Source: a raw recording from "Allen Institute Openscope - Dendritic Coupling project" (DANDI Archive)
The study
The authors image distal apical dendrites and cell bodies of pyramidal neurons in mouse visual cortex together, while mice see habituated visual patterns that are sometimes violated, to test predictive coding ideas.

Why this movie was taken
It is one of many recordings across mice, sessions and stimuli, and was not chosen for what it shows. An awake, head-fixed female mouse (662470, Rbp4-Cre;Camk2a-tTA;Ai93, 93 days old), free to run on a wheel, expresses GCaMP6f in layer 5 pyramidal neurons (brighter when calcium rises with activity). Two-photon imaging of the anteromedial visual area, two planes at once: left, nominal depth 17 µm, aimed at apical dendrites; right, 339 µm, aimed at cell bodies. A bright cell can ghost at the same spot in the other panel. Gabor sequences run throughout (four 0.3 s images, then 0.3 s blank, every 1.5 s); pattern-violating sequences at 7.8-12.0 s and 24.3-27.0 s. Mean running speed is listed as 0 throughout. The clip lasts 50.18 s, 160 frames, about 0.31 s apart, each averaging 3 raw frames (9.5 Hz), so single images are blurred together. Motion-corrected and denoised by the authors; contrast fixed but separate per panel, gamma 0.7. Scale not recorded.

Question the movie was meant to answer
Does activity in the dendritic and cell-body planes, and the coupling between them, differ between regular and pattern-violating sequences?

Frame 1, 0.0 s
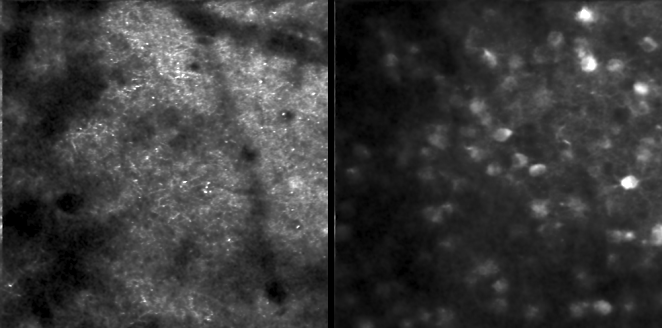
Layer 5 pyramidal neurons span the cortex: their cell bodies sit deep and send spikes out, while each apical dendrite climbs to a tuft near the surface. In other work, tufts receive much of the feedback from higher areas and somata more of the feedforward drive, and dendritic calcium spikes or back-propagating action potentials can link the two. Predictive coding proposes that a violated expectation changes the balance between these inputs, so the experiment compares both compartments during regular and violating Gabor sequences. GCaMP6f reports calcium, an indirect and slower readout of spiking.

In this first frame, during regular sequences, the superficial plane is a dense felt of fine processes with scattered bright points, probably tuft branches and spines cut in cross-section, crossed by unlabelled blood vessels. In the deep plane, a few somata are very bright, one with dendrites leaving its body, while many are faint. Several faint ones are rings, as expected when GCaMP stays out of the nucleus; the brightest filled cells may be active, or may simply have high indicator levels or resting calcium. One frame cannot separate these. Tissue on one side is dim in both planes, probably shadowed by overlying vessels, so dimness there need not mean silence. No tuft can yet be matched to its soma.

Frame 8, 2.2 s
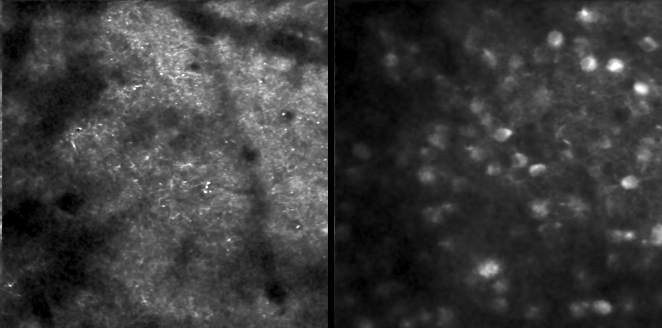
Layer 5 neurons are firing in brief bouts, mostly staggered but with one shared onset. Two separate upper somata, both faint rings at 0.6 s, jump within the same frame at 0.9 s. One has lost most of its rise by 1.6 s; the other, with its proximal dendrites lit, stays near peak at 1.3 s and falls slowly through 2.2 s, probably after a longer burst. The fast rise and slower fall fit spiking followed by calcium clearance and GCaMP unbinding. A neighbour decays, then rises again at 1.9 s, and a soma far from all of these flares only at 2.2 s. The cell with visible dendrites at the start has dimmed, so its brightness was at least partly activity. Several bright cells barely change, which probably reflects high indicator or resting calcium.

In the tuft plane, two small streaks away from any active soma light at 0.9 to 1.3 s, with the paired somatic onset, and a few other short branches brighten by 2.2 s while most of the felt stays steady. These are local or single-cell dendritic events with unknown parents. The round glows over the bursting somata are ghosts. With regular sequences running throughout, the shared onset could be a common stimulus response or chance.

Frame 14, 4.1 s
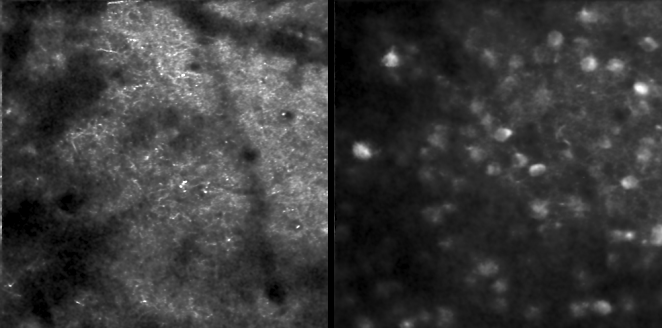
Layer 5 activity keeps passing from cell to cell, but two somata on the dim side now rise within the same 0.3 s frame. Both were faint at 3.5 s, bright at 3.8 s and still bright at 4.1 s, showing that the dimness there hid responsive neurons. They may share input, perhaps from one Gabor image, but a single coincidence could be chance. Before that, the soma that flared at 2.2 s decayed over about a second, another peaked at 2.5 s and faded, and one at the edge of the field lit at 2.8 s.

The tuft plane changed over the same interval: the branch lit at 2.2 s faded, while at 3.8 to 4.1 s fine branches and a separate cluster of puncta brightened. None lies over the two active somata, so they are not ghosts. Back-propagating spikes or dendritic spikes could explain the near-simultaneous timing, but so could unrelated cells. Regular sequences are still running, so this is baseline.

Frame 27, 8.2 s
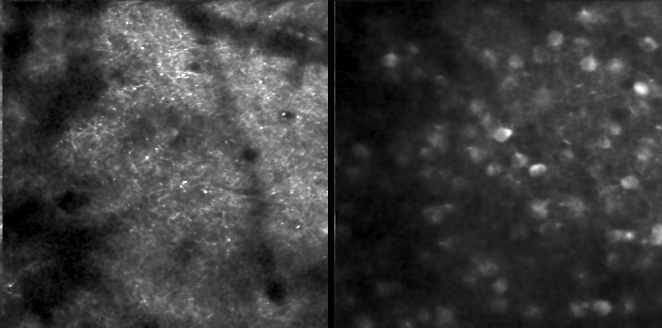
The two layer 5 somata that rose together separate in time, and then the upper one fires again with the same tuft branch. The upper soma has largely decayed by 4.7 s, while the lower rises a second time at 4.7 to 5.0 s and nears baseline only by 6.9 s, so any shared input drove them unequally. A soma just below the upper one lights at 5.4 s and is gone by 6.3 s.

At 6.9 to 7.3 s the upper soma bursts once more, together with another soma nearer the middle of the field; both peak at 7.3 s and fall sharply by 7.6 s. The fine tuft branch that had lit with the upper soma at 3.8 to 4.1 s brightens in these same two frames and fades with it. The branch does not lie over that soma, so it is not its ghost. Two matching episodes suggest that it may belong to this cell, through back-propagating spikes or a dendritic spike, although common drive could do the same.

The violating sequence began at 7.8 s. By 8.2 s one persistently bright mid-field soma is brighter, so it is probably active too, but neither compartment shows a widespread surge. That is too early to judge a violation response.

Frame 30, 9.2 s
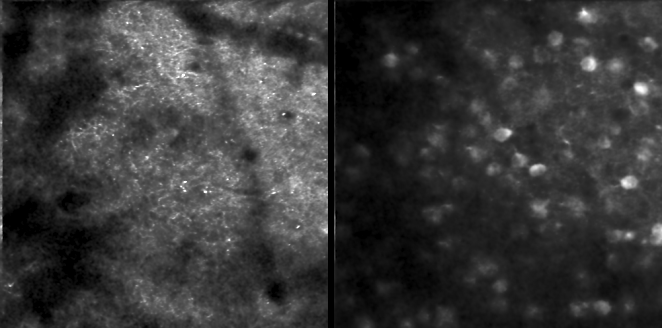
Layer 5 firing continues through the first violating sequence as separate bouts, not as a population-wide surge. One already visible soma in the upper deep plane flared at 8.5 s, had partly decayed by 8.8 s and was still above its starting level at 9.2 s, consistent with a brief burst followed by slower calcium and indicator decay. A cell near the top edge brightened by 8.8 s and stayed up, and the soma with visible dendrites began to rise only at 9.2 s. The persistently bright soma that had brightened at 8.2 s dimmed again, supporting real activity on top of a high baseline.

These staggered onsets could reflect preferences for different images in the sequence, mismatch signals or spontaneous firing; similar bouts occurred during regular sequences, so one trial cannot show a violation response.

Most of the tuft plane is steady, but one compact cluster brightens at 8.2 s, peaks at 8.5 s and is gone by 8.8 s. It lies away from any active soma, so it is a brief dendritic event, and it starts a frame before the upper soma flares, though nothing shows that they are connected. The diffuse glow over that soma is its ghost, and is not evidence of coupling.

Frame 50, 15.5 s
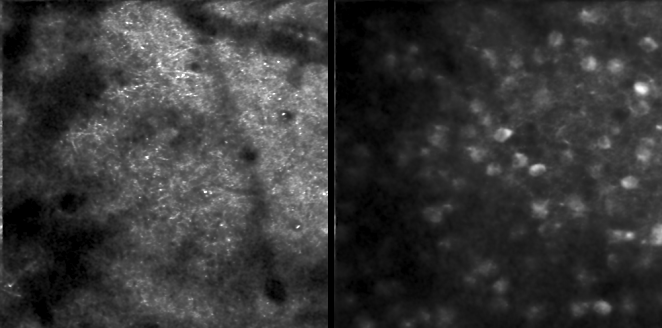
Layer 5 produces two clustered bouts late in the violating sequence, then quiets after regular images resume at 12.0 s. At 9.5 s three well-separated somata are intense together: the upper soma that flared at 8.5 s, the soma with visible dendrites, whose dendrite bases also light, and one at the edge of the field. All are fading by 10.1 s. A lower-edge soma fires at 10.1 s, and two dim-side somata rise by 10.4 s, one of them the cell that earlier fired with a fine tuft branch; this time the branch stays dark, as expected if weaker firing fails to reach the tuft. A soma low in the field then flares at 10.7 to 11.0 s, joined at 11.0 s by two others, and decays through 13.3 s. Almost no somatic activity remains from about 13 to 15.5 s.

The tuft plane shows little that is not the ghost of a bursting cell. A tight cluster of puncta, raised since about 3.8 s, fades gradually by 11.4 s; such a slow change could be sustained local calcium or a small depth change, and is not a brief spike. The somatic clusters and the lull hint at a violation effect, but one trial cannot separate that from spontaneous fluctuation.

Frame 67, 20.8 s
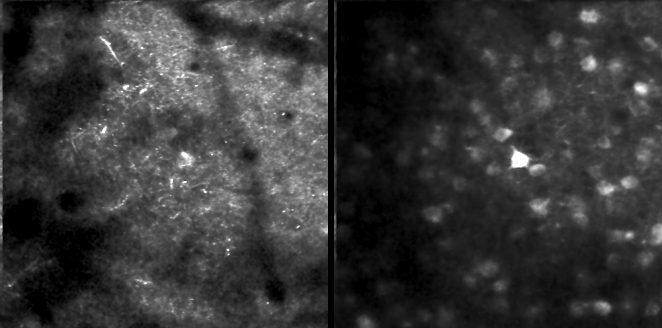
Layer 5 wakes from its lull in two steps while regular sequences run. The first is at 16.4 to 16.7 s, when a persistently bright mid-field soma and a faint cell beside it jump together, with a smaller rise in a distant soma. A patch of upper tuft begins brightening at 16.1 s, before these somata, and peaks with them; its parent is unknown. The mid-field soma bursts again, harder, at 18.3 s without a comparable tuft event and fades by 19.9 s. A diffuse, grainy brightening of the tuft plane near 17.4 s has no branch shape and may be a small depth change.

The second step is stronger. One long branch and many separate short segments are already visible at 20.5 s, when an upper soma is up but the later brightest cell has barely begun. By 20.8 s the branches peak, that cell, a faint ring until 19.9 s, is intense with its dendrite bases lit, and another soma nearer the edge jumps too. The blob over the brightest soma is its ghost, but the branches are not. They could be one tuft or several, filled by a dendritic calcium spike or back-propagating spikes. The early branch signal may mean that dendrites led, or only that thin dendrites report sooner. No violation is running.

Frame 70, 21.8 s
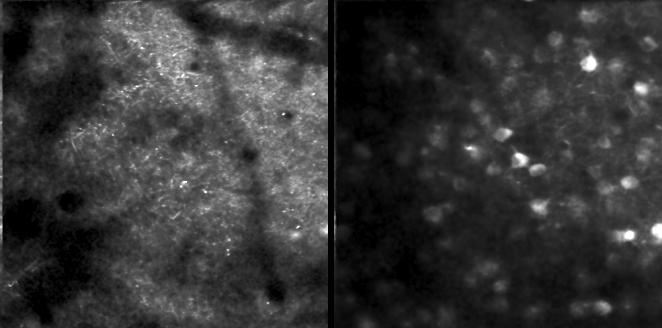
The episode seen at 20.8 s breaks up as its cells recover, and a second group of layer 5 somata fires. The brightest soma stays intense at 21.1 s, then dims, and its darker nuclear region reappears by 21.8 s, as expected when calcium clears after a burst. A lower neighbour peaks at 21.1 s. At 21.8 s four other somata, widely separated, are bright together; three jump within one frame. Shared input, perhaps from one image, is possible, but these are regular sequences, so synchrony here needs no violation.

In the tuft plane, the long branch and nearby segments fade at 21.1 s and are nearly gone by 21.5 s, while the surrounding felt and many puncta keep their pattern. That weakens the depth-shift explanation and favours real dendritic calcium transients. A few central segments brighten or persist later, so several tufts may be involved. Faster clearance in thin dendrites could explain why branches fade before the soma, but their link remains unproven. The two new spots toward the edge match active somata and are probably ghosts.

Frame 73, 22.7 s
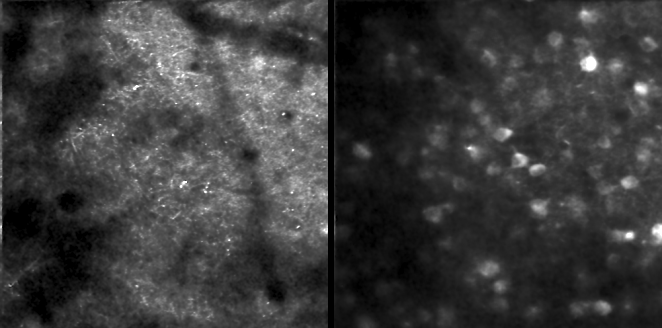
The second group of layer 5 somata is settling while new cells begin to fire, so the activity again hands over between neurons without a population-wide burst. Of the cells bright together at 21.8 s, the one at the edge of the field dims and regains a darker centre, and its neighbour shrinks to a smaller bright core. Others stay high, probably from continued firing or high baselines. Meanwhile a soma on the dim side and another low in the field brighten most clearly by 22.7 s. The lower one had begun to rise at 22.4 s, so their onsets may be close but need not share one input.

In the tuft plane, a short segment lights at 22.4 s and persists, and a few central puncta strengthen. Neither lies over a newly active soma, so both are probably local or single-tuft calcium events. The edge spot fades with its soma, supporting its reading as a ghost. All this still precedes the second violation, adding to the baseline against which it must be judged.

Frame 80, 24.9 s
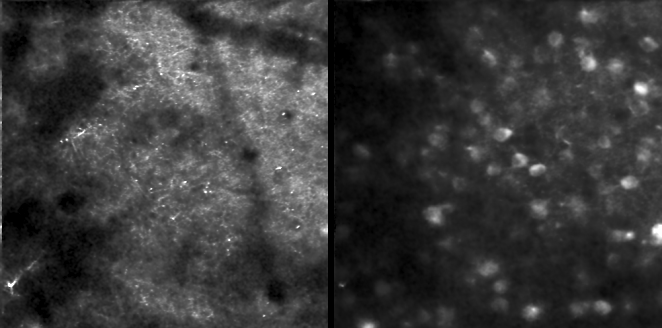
Layer 5 calcium activity now includes a strong dendritic event that begins just before the second violation (24.3 s) and repeats after it starts. In the dim corner of the tuft plane, a forked branch starts to rise at 23.7 s, is intense at 24.0 s, dips by 24.6 s and peaks again at 24.9 s, probably two dendritic spikes or bouts of back-propagating spikes. The tiny spot at its position in the deep plane is probably its ghost. A faint soma at the nearby edge of the deep plane rises in the same two steps, so it is a candidate parent, though no connecting trunk is visible.

The pair from 22.7 s peaked at 23.0 s and faded. An upper soma flared at 23.7 s and had largely decayed by 24.3 s, and the bright edge soma fired again at 24.0 to 24.3 s, when two other short tuft segments also lit. These onsets all precede the violation.

After onset, a thin process in the deep plane lights at 24.3 to 24.6 s. Two separate low somata then rise together at 24.6 s and peak at 24.9 s, with a tuft branch and aligned puncta that overlie neither. This clustering could be a response to the violating images, but similar clusters occurred in regular sequences, so it is not yet evidence of mismatch.

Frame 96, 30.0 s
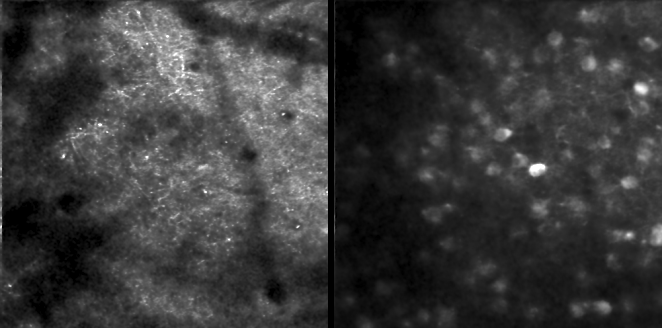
Layer 5 firing goes on through the end of the second violation (27.0 s), quietens, then returns with another strong event in both planes. The forked branch and nearby edge soma decline together by 25.9 s. A diffuse upper soma flashes at 26.2 s. At 26.5 s two dim-side somata are bright, and beside them lights the same fine branch that accompanied the upper one at 3.8 and 7.3 s. This third pairing makes a shared cell more likely, and it falls inside a violation where the others did not. The lower soma is near baseline by 27.5 s; the upper peaks at 26.8 s, fires again at 28.1 s with only a faint branch signal, and fades by 30.0 s. A soma low in the field also bursts at 26.8 s.

Two adjoining edge somata start at 27.1 s and peak at 27.5 s, when several scattered tuft segments light and fade. Starting within half a second of the violation's end, they could respond to its last images or to the return of regular ones. Few new bursts appear from 28.7 to 29.7 s, echoing the earlier lull.

At 30.0 s an already bright mid-field soma bursts while many upper tuft segments and a dim-side cluster brighten. The smudge over that soma is probably its ghost; the distant branches are not. Coupling is plausible, again during regular sequences.

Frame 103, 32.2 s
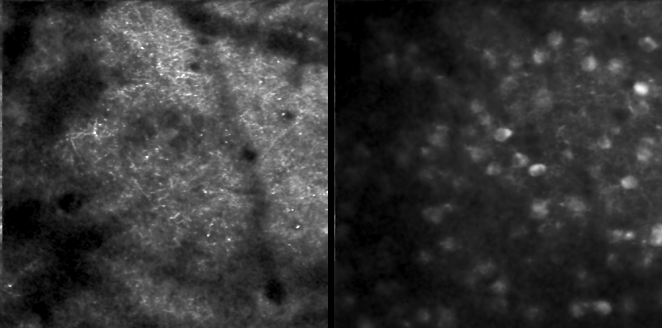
The mid-field soma that burst at 30.0 s is recovering, and layer 5 firing passes to other cells. It is still intense at 30.3 s, drops to about half by 30.6 s and then settles more slowly to its usual high baseline, as expected when spiking stops and calcium clears. A dim-side soma peaks at 30.3 s and fades with it. A diffuse upper soma, probably out of focus, and another farther toward the edge are both brighter at 31.6 s and weaker by 31.9 s, then a different upper soma rises at 32.2 s.

In the tuft plane, most of the segments have fallen well below the soma's relative level by 30.6 s, but one bright upper segment fades as slowly as the soma. Faster decay in dendrites than in somata is known from other visual cortex work [PMC6974354], so the order does not show that dendrites stopped firing first, and the exception suggests more than one branch type or cell. A long, straight process beside a vessel becomes faintly visible, too weakly to count as a clear event; a small depth change could reveal it. Dim-side branches brighten at 32.2 s without a comparably bright soma burst in view. These could be local dendritic events or tufts of cells outside the deep plane, all during regular sequences.

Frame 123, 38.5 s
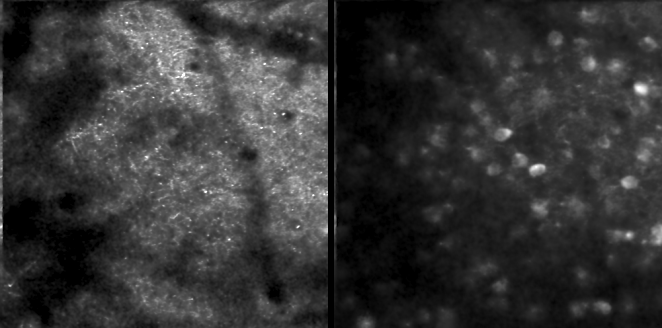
Layer 5 produces another strong event in both planes, again during regular sequences, before falling quiet. First, isolated cells fire: a soma near the edge at 32.5 s, then a compact one at 32.8 s, with a short tuft segment lit at 32.8 s. The dim-side branches have faded by then.

At 33.8 s the long process beside the vessel, faint until 33.1 s, turns bright together with several separate central tuft segments. In the same frame a soma low in the field bursts, as does the soma with radiating dendrites. The branches dip, then most light again at 34.7 s; the low soma dips too and reaches its strongest level in that frame, while the radiating cell is by then nearly back to baseline. The branches' double peak therefore matches the low soma best. None of these segments lies over it, and its ghost is a separate glow. Back-propagating spikes or dendritic calcium spikes in one neuron could explain the match, although no trunk is traced and shared drive is possible. The branches fade within about a second, while the soma takes until 37.6 s, probably with continued spiking. Other upper segments join at 34.7 to 35.0 s and may belong to another cell.

From about 36.6 s few cells fire; a mid-field soma and a lower-edge one rise slightly at 38.5 s. This quiet stretch shows that lulls need no violation.

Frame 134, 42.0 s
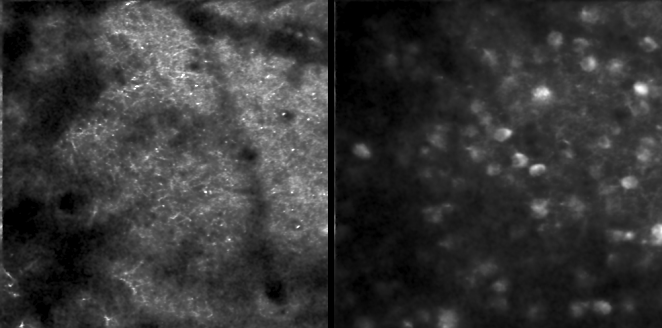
Layer 5 neurons stay mostly quiet until about 40.7 s, apart from single bouts such as an upper soma at 40.1 s, then enter another episode involving both compartments during regular sequences. The lower-edge soma active at 38.5 s fades by 39.8 s. A soma at the edge of the field jumps at 41.0 s and is still bright when a mid-field soma peaks at 41.3 s; the mid-field cell has largely recovered by 42.0 s, consistent with a brief burst. By then a previously diffuse upper soma and a dim-side soma have risen sharply.

The dendritic part builds more slowly. Several well-separated, forked dim-side branches flicker weakly at 39.4 s, begin to rise by 41.0 s and are clearly lit at 42.0 s. A different lower-edge soma, broad and round, rises over the same steps. One branch overlies that soma and may include ghost signal, but the soma is a real, wider body visible between events, and the other branches lie well away from it. They probably report back-propagating spikes or dendritic calcium spikes, and the shared time course makes this soma a candidate parent. Coming 15 s after the second violation, this further weakens any exclusive link between large two-plane events and violations.

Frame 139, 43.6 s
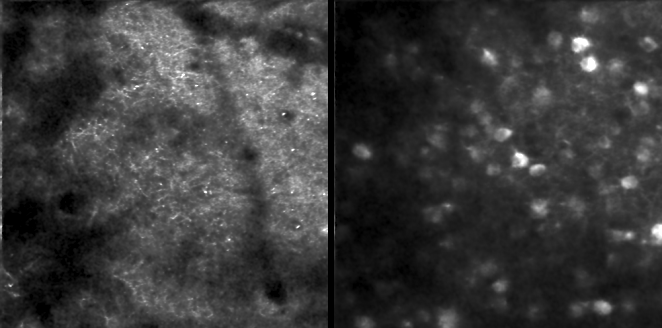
The dendritic side of this episode strengthens, then activity moves to a cluster of somata with little sign of it in the tufts. The forked dim-side branches hold a moderate level through 42.3 s, brighten sharply together at 42.6 s and are largely down by 43.6 s; a separate process nearby flashes at 42.6 to 42.9 s in step with them. Such co-activation suggests that these branches belong to one tuft or receive common drive. The lower-edge soma also brightens at 42.6 s but fades more slowly, which fits it as a candidate parent, though no trunk connects them.

The diffuse upper soma has decayed by 42.6 s. At 43.2 s, one of two adjoining upper somata jumps from a faint arc to intense; its partner rises too and peaks at 43.6 s, when a mid-field soma, the edge soma and another upper soma also fire. This is the most extensive somatic activity in the movie so far, and it could reflect shared input during regular sequences. No comparably widespread tuft event accompanies it, so somatic bursts need not produce visible tuft calcium here. Their tufts may lie outside the imaged plane, or spikes may weaken on the way up; in other work about 40% of somatic events were lost before the distal tuft [PMC6974354].

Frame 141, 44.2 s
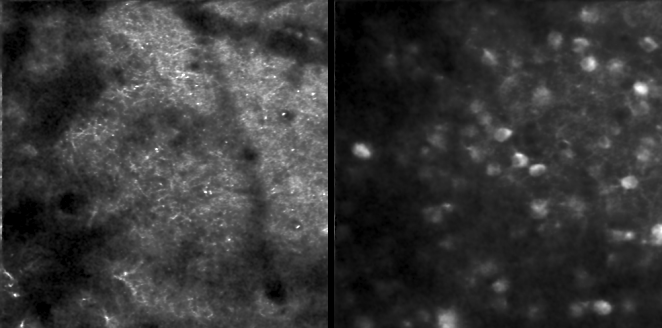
The forked dim-side tuft branches fire again, and the lower-edge soma rises with them again. A few of these branches begin to brighten at 43.9 s, and by 44.2 s several well-separated ones are intense together. The lower-edge soma climbs over the same two frames. This repeated pairing strengthens the idea that these branches share a tuft and that this soma is a candidate parent, linked by back-propagating spikes or dendritic calcium spikes. Common drive to separate cells would look similar, and the branch overlying that soma may include its ghost.

A dim-side soma also jumps at 43.9 s and stays bright, and a low soma in the field shows a smaller peak in that frame. The faint glow at the dim-side soma's position in the tuft plane is probably its ghost.

Meanwhile, the two adjoining upper somata and the mid-field soma are recovering. The first upper soma is back to a faint arc by 44.2 s; its partner has lost a similar share of its rise but looks brighter because it started from a higher baseline. Regular sequences are still running, so the recurrence needs no violation.

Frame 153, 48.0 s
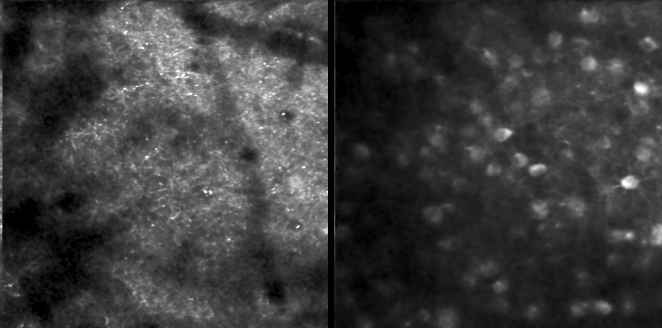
Layer 5 activity shifts from the dim-side tuft event to isolated somatic bursts, still during regular sequences. The forked branches that fired at 44.2 s have mostly faded by 44.8 s, while the lower-edge soma dims over one to two seconds. The dim-side soma also decays slowly. This fits faster calcium decay in thin dendrites, but does not prove that the branches and lower-edge soma are one cell.

An upper soma fires at 45.1 s and again at 46.1 s, fading by 46.7 s, and a diffuse upper soma flares at 45.4 s and is well down by 46.1 s. A short tuft segment far from both lights only at 45.1 to 45.4 s. From 46.7 s the soma with visible dendrites rises; at 47.0 s it is intense with its radiating proximal dendrites lit, probably through back-propagating spikes, and it is recovering by 48.0 s.

The round glow over this cell in the tuft plane is its ghost. A small segment beside the vessel, a short way from the ghost, brightens weakly at 46.7 to 47.0 s, so a modest dendritic partner is possible. No widespread tuft event is seen alongside these bursts, so strong somatic firing can occur with little visible tuft calcium here, although that cell's tuft may lie elsewhere.

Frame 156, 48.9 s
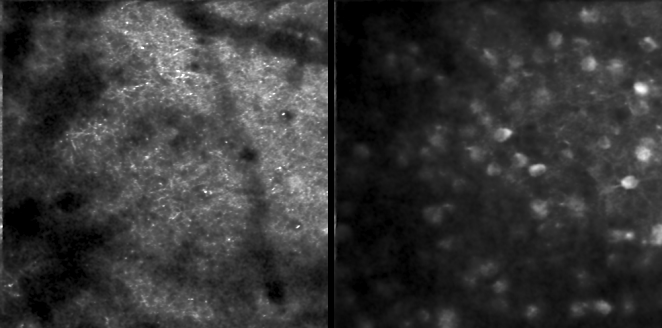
The dim-side tuft branches and the lower-edge soma activate together again, briefly, while the rest of layer 5 stays fairly quiet. At 48.3 s several separate tuft segments, apparently part of the set that fired at 44.2 s, light within one frame and the lower-edge soma brightens with them. The branches are weaker by 48.6 s and nearly gone by 48.9 s, while the soma settles back more gradually. This further repeat makes a shared cell more likely, through back-propagating spikes or a dendritic calcium spike, but common drive is still possible. The segment over that soma may include its ghost; the distant ones do not.

A soma near the opposite edge starts rising by 48.6 s and is clearly brighter at 48.9 s, probably a new burst, with no widespread tuft event alongside it. The soma with radiating dendrites keeps dimming as its calcium clears. Regular sequences are still running, so neither event needs a violation.

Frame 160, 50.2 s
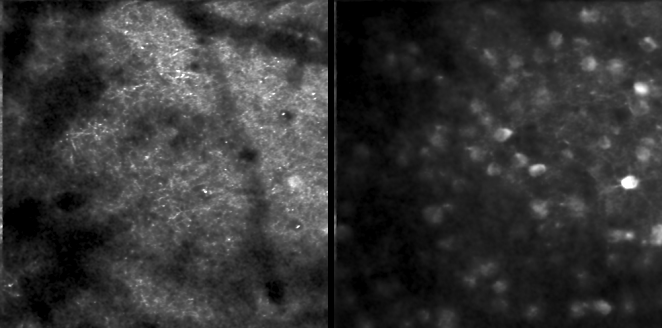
The layer 5 soma with radiating proximal dendrites bursts again, about two and a half seconds after its last peak. It begins rising at 49.2 s, peaks at 49.5 s with its dendrite bases lit, probably by back-propagating spikes, and is still well above its starting level at 50.2 s. It stays high longer than after the 47.0 s burst, which suggests more spikes, although both peaks are near the top of the display range and cannot be ranked. The soma just above it, rising at 48.9 s, is already fading by 49.2 s, so the two bursts are staggered.

In the tuft plane, the glow over the bursting cell is its ghost. A short curved segment beside the vessel and a group of puncta toward the edge also flash at 49.5 s and are largely gone by 49.9 s. They lie away from that soma, so they are probably real dendritic transients. The same curved segment brightened weakly with this soma at 33.8 and 47.0 s, so it may belong to its tuft, but it stayed dark during the soma's bright episodes near 0.3 and 9.5 s. Coupling that varies from burst to burst, or chance, could explain this.

The clip ends during regular sequences. Strong somatic and dendritic events recurred without violations, and two violation trials cannot show whether activity or coupling differs.

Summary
Layer 5 pyramidal neurons link deep somata, which send spikes out, to superficial apical tufts; other work shows that back-propagating spikes and dendritic calcium spikes can couple them. GCaMP6f showed mostly staggered somatic bouts with fast rises and slower decays, never a population-wide surge. Some cells fired close together (0.9, 3.8, 9.5, 21.8, 43.6 s), while several stayed bright, probably from high indicator or resting calcium.

Three somata burst together at 9.5 s and more at 10.7 to 11.0 s in the first violation (7.8 to 12.0 s), then firing nearly ceased from about 13 to 15.5 s. Strong events in both planes came at 20.8, 30.0, 33.8 to 34.7 and 42.0 to 44.2 s, all during regular sequences. A forked tuft branch rose from 23.7 s, before the second violation (24.3 to 27.0 s), and peaked again at 24.9 s. From 41.0 s, a set of dim-side branches and a lower-edge soma rose together repeatedly (42.0, 42.6, 44.2, 48.3 s). The soma with radiating dendrites burst last, at 47.0 and 49.5 s.

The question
Not answered for violations; the movie gives suggestive evidence about coupling itself. Somatic activity averaged higher during the two violations than in regular sequences, but windows of the same length placed elsewhere matched or exceeded this difference 13% of the time, and tuft activity was not higher. A later recording of this mouse showed no increase in either plane. The largest two-plane events fell outside violations, while smaller ones occurred inside them (24.6 to 24.9, 26.5 s). One branch lit with the same soma in both conditions. Lulls followed both violations, but a similar one came around 36.6 to 39 s without a violation. Two trials, 0.3 s averaging, ghosts and no traced trunks prevent a comparison. Running was listed as zero, but arousal was not shown.

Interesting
1. Certain branches and somata repeatedly rose together: several dim-side branches with the lower-edge soma (42.0, 42.6, 44.2, 48.3 s), a fine branch with one dim-side soma (3.8, 7.3, 26.5 s), and central branches with a low soma (33.8, 34.7 s). Each may be one neuron. Fairly sure of the timing for the first two, moderately for the third; unsure of the parents. Test: trace trunks in a z-stack and correlate ghost-corrected signals.

2. Most branches faded before their active somata (20.8, 34.7, 42.6, 44.2, 48.3 s), though one segment at 30.0 s did not. Slower somatic kinetics are known from other work [PMC6974354] and are the likely cause. At 20.5 s branches were also visible before the brightest soma, so dendrites may lead, or may simply report sooner. Low confidence on which. Test: fast imaging of an identified cell.

3. Coupling looked uneven. The dim-side soma fired at 10.4 s with its branch dark, and the soma with radiating dendrites had a nearby curved segment at 49.5 s, weakly at 33.8 and 47.0 s, but not at 9.5 s. Loss of about 40% of somatic events before the tuft is reported [PMC6974354], so weak spiking may fail to invade. Low confidence. Test: sparse labelling with simultaneous soma, trunk and tuft imaging.

